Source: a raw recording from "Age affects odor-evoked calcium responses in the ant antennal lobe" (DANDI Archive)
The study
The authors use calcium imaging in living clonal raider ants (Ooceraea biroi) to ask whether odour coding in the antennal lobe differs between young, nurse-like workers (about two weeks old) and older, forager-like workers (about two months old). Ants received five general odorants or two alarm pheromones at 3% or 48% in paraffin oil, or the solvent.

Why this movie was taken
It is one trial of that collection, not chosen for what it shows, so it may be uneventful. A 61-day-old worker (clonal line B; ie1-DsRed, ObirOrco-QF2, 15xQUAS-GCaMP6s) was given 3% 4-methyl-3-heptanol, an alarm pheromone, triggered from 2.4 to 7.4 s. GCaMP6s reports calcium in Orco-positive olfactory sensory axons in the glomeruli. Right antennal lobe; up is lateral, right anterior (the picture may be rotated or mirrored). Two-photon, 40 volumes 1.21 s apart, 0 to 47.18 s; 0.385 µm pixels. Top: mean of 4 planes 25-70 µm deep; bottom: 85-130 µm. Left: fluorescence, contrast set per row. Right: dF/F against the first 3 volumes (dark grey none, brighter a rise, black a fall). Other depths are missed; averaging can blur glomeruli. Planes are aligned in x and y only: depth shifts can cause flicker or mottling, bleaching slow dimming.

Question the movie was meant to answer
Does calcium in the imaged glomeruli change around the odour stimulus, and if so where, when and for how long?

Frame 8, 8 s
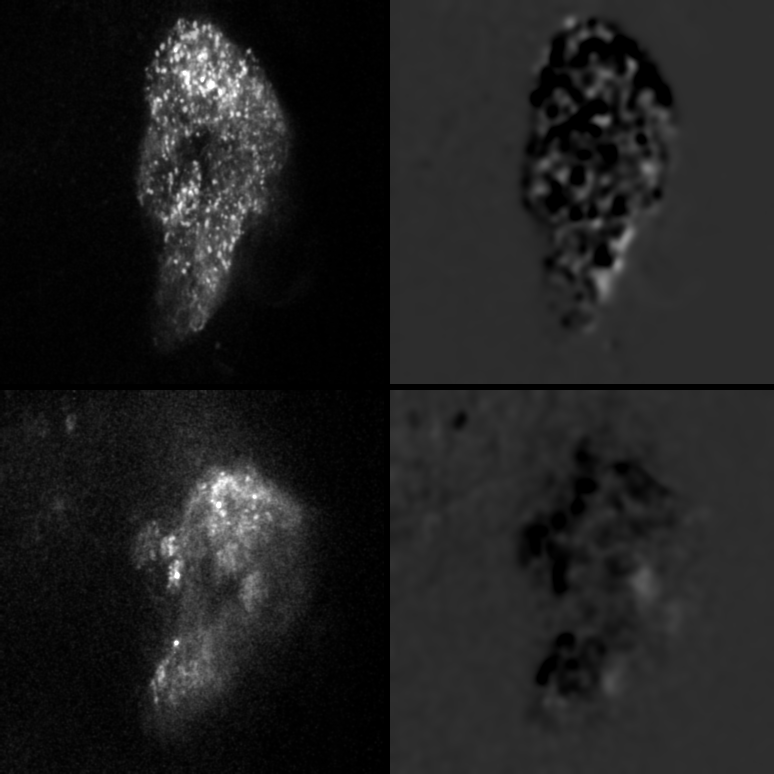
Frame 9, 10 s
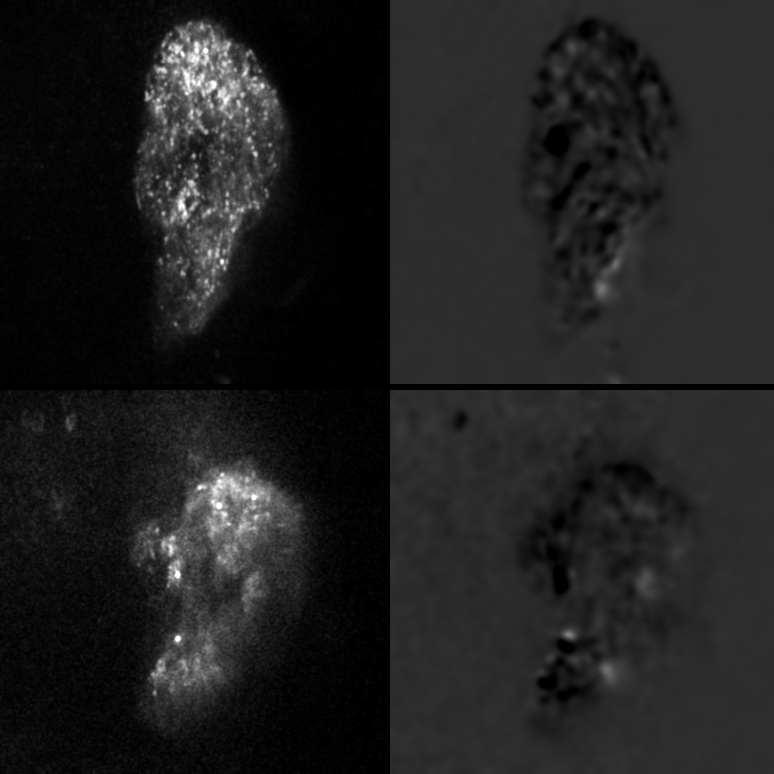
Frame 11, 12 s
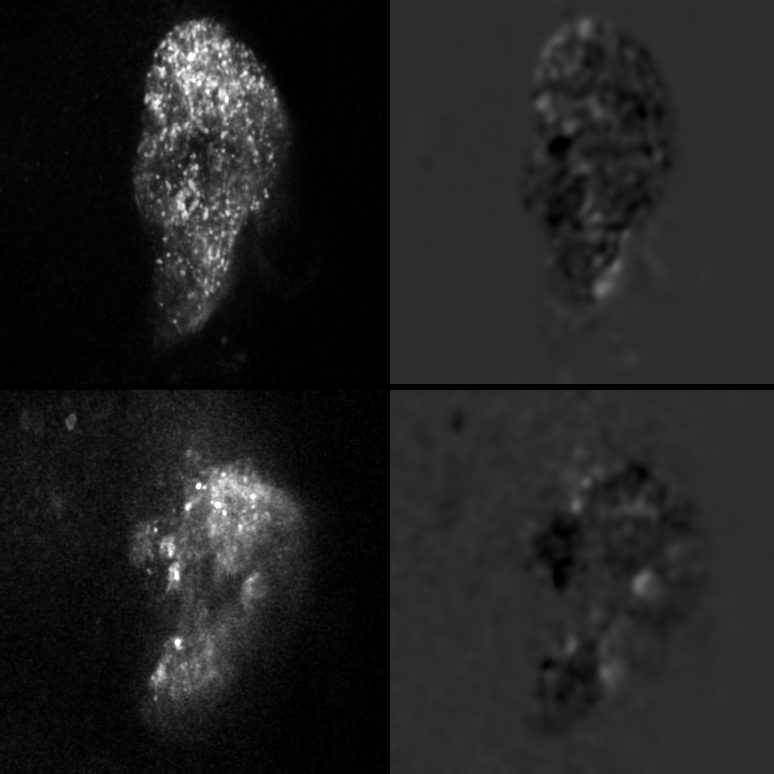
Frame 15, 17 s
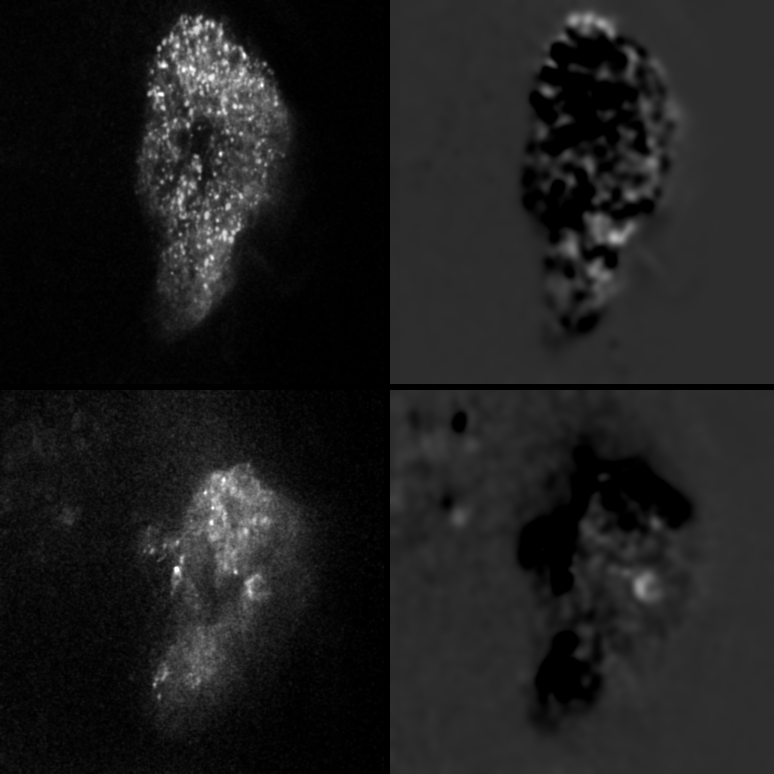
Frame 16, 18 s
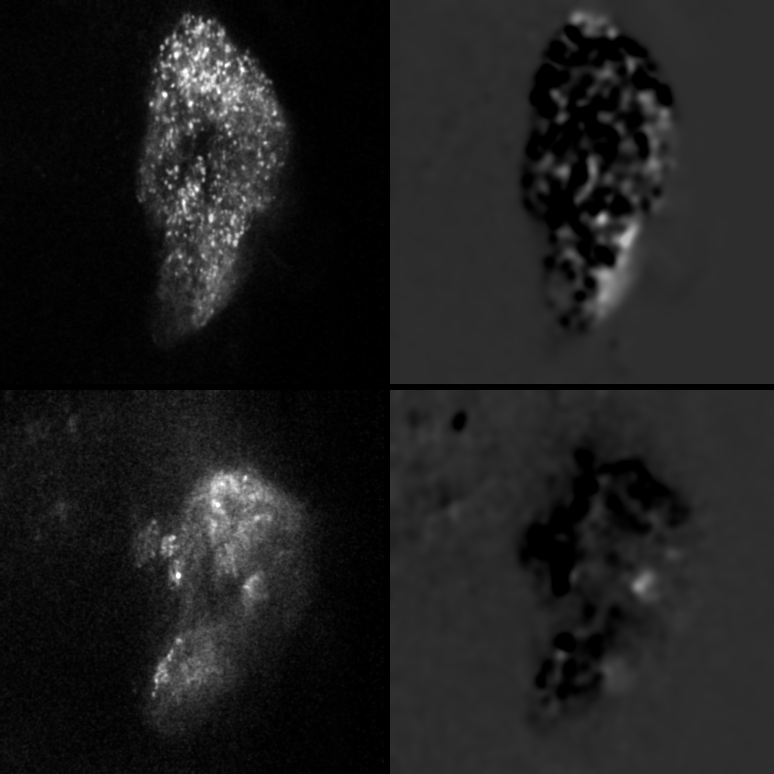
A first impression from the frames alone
Two deep glomerulus-like patches rise late, around odour offset, and outlast the odour by 20 s or more. Seen: both patches emerge near 8 s, about when the trigger ends (7.4 s), grow from 12 to 15 s while the brain is nearly still, peak near 60% above baseline and then fade over tens of seconds. Established: receptor neurons usually respond within about a second of odour arrival, and GCaMP6s decay takes seconds, so a slow onset and long tail need another cause. Inference: odour may arrive late or linger, a low dose may recruit receptors slowly, firing may persist after the odour, or the rise may be partly an odour-offset response. The last is not in the notes and fits the timing as well as a slow ON response. The first lurch hides the exact onset.

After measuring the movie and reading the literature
Two glomeruli give slow, long pheromone responses
Two small deep spots in an ant's smell centre brighten a few seconds after an alarm-pheromone valve opens and stay bright for at least about 20 seconds after it closes; a similar pair lights up in all four trials examined from three ants, so this looks like an ordinary pheromone response, though why it is late and long was not tested.

No solvent trial, odour measurement, pulse-length series or depth correction was available, so what follows establishes the response better than its cause.

After a five-second valve opening for 3% 4-methyl-3-heptanol, two compact deep patches of receptor-axon terminals brighten in this old clonal raider ant. With a local surround subtracted they average 0.40 and 0.54 above baseline over frames 9-14; 0 of 416 other discs reach this (maximum 0.10). The lobe lurches at frames 6-8, but the growth frames are nearly still. At 30-39 s the patches remain at 0.28 and 0.21, above the null's 99th percentile of 0.19. Beyond 40 s they are near the drift limit, and in the repeat trial and ant 3 they fall within it.

The pair appears in 4 of 4 trials of this odour and dose, from 3 of 3 ants. The third ant is noisy, and the spacing differs by roughly 15 µm between ants, so identity across ants is probable rather than proven. In 1 of 1 ethylpyrazine trials of this ant both sites are flat, even when searched 12 px around, while the same measure finds a different patch. Plane averaging and uncorrected depth motion could blur timing or amplitude, but are unlikely to create an odour-dependent, recurring pair.

The late onset is seen. Across eight non-independent traces the mean is 0.03 at 6.0 s, 0.11 at 7.3 s, 0.26 at 8.5 s and 0.48 at 14.5 s. Because one volume takes 1.21 s and the valve closes at 7.4 s, an offset response is not excluded. I favour a delayed ON response because the authors treat frames 1-5 as preceding typical responses and take the peak from frames 9-14, 9.7-15.7 s, so several frames of lag are normal here. Two hints agree but are weak: the ethylpyrazine patch also rises at 7.3-8.5 s, and one 48% ketone patch is up by 4.8 s, though not beyond that movie's null.

The tail could be lingering odour, persistent receptor activity, slow indicator decay or partly drift. Prolonged receptor-neuron signals are known in flies (PMC5960692) and moths (PMC11449909).

The source paper (PMC11265976) reports that alarm pheromones excite a handful of glomeruli and, by its Figure 3 caption, plots their time courses at 48%; figures could not be viewed. What is left as new is small: the 3% time course and its tail. This is a repeatable pheromone response whose timing is probably ordinary for this rig.

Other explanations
1. Offset response (about 10%; not excluded). FOR: the first clear rise is at frames 7-8, and volume 7 (7.3-8.5 s) straddles valve closing at 7.4 s. AGAINST: the authors' usual response window starts after frame 5, the rise continues to about 14 s, and odour probably reaches the antenna late. The 48% early-onset evidence is weak. Needs a pulse-length series.
2. Depth shift or motion artefact as the cause of the pair (about 3%). FOR: lurches at frames 6-8, 15-16 and 27-28; B dips in them; planes are averaged and uncorrected in depth. AGAINST: elevated in still frames, 0 of 416 null discs, recurs in 3 ants, absent with ethylpyrazine.
3. Pure delivery effect, i.e. late or lingering odour followed faithfully (about 30%, nested in the main explanation). FOR: similar onset in 4 of 4 trials. AGAINST: A rises more slowly than B in this trial (half-rise frame 11 against 8), but in the repeat both are at frame 8, so this is not a firm distinction.
4. Air puff, arousal or spontaneous activity (about 4%). AGAINST: the odour difference within the ant and the recurrence across ants. Only one other odour was checked and no solvent.
5. Local drift or bleaching making part of the tail. FOR: beyond 40 s the patches only slightly exceed the null 99th percentile here, and in the repeat and ant 3 they fall below it. Likely contributor late, not to the rise.

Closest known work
Nearest: PMC11265976 (opened, in passages). Same species, line, odour, rig and dataset; few pheromone-responsive glomeruli, peak window 9.7-15.7 s. Left as new: only the 3% time course and its tail of tens of seconds, which I did not find in its text.
PMC5960692 (opened, passages): Drosophila receptor-neuron axon calcium is on, off or prolonged, all three common, with a measured near-rectangular odour pulse. Same: receptor-axon calcium outlasting odour. Differs: fly, 10 s pulses, most back at baseline within the 20 s recording.
PMC11449909 (opened, passages): moth pheromone receptor neurons show sustained activity long after the stimulus; lists prolonged firing in several insects and suggests adhering odour or receptor sensitisation. Differs: moth electrophysiology; spiking to long pulses ends with the stimulus before later sustained activity.
Hart et al. 2023, the earlier study of this ant (reference 18): tried as PMC10334690, an id recalled from memory and unverified; not in the open collection, not read.

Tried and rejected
- Motion artefact: null discs, plane similarity and surround subtraction; rejected for the rise.
- Could the processing create it? Averaging four planes 15 µm apart can dilute or blur a glomerulus and mix depths, and uncorrected z motion makes flicker; the dF/F panel's baseline of 3 volumes is noisy. I used fluorescence, not that panel. The same processing leaves the sites flat with ethylpyrazine, so it is unlikely to have made the pair. It limits amplitude, onset to about one volume, and the tail.
- Results against or weakening my reading: the tail beyond 40 s is within the null 99th percentile in the repeat trial (A 0.23, B 0.13; 99th 0.35) and in ant 3 (0.28, 0.25; 99th 0.44). Ant 3 null discs reach 0.51 in frames 9-14. Patch C is clear in this movie and ant 2, but not in the repeat trial (2.7% of null discs reach it) or ant 3 (3.7%). The 48% early onset is not beyond its null, though that null includes real responders.
- The A-to-B vector differs by roughly 15 µm between this ant and ants 2 and 3, so cross-ant identity is probable, not proven.
- A shallower site near B in the ethylpyrazine movie (top panel 237,297) shows a 0.3-0.4 bump at frames 20-23 beside reduced plane similarity; treated as possible motion.
- 48% movie: its deep patch alternates between frames, so its decay was not used; the 'edge' site showed no rise.
- My first draft claimed over 30 s persistence and a firm 48% comparison; both were narrowed.

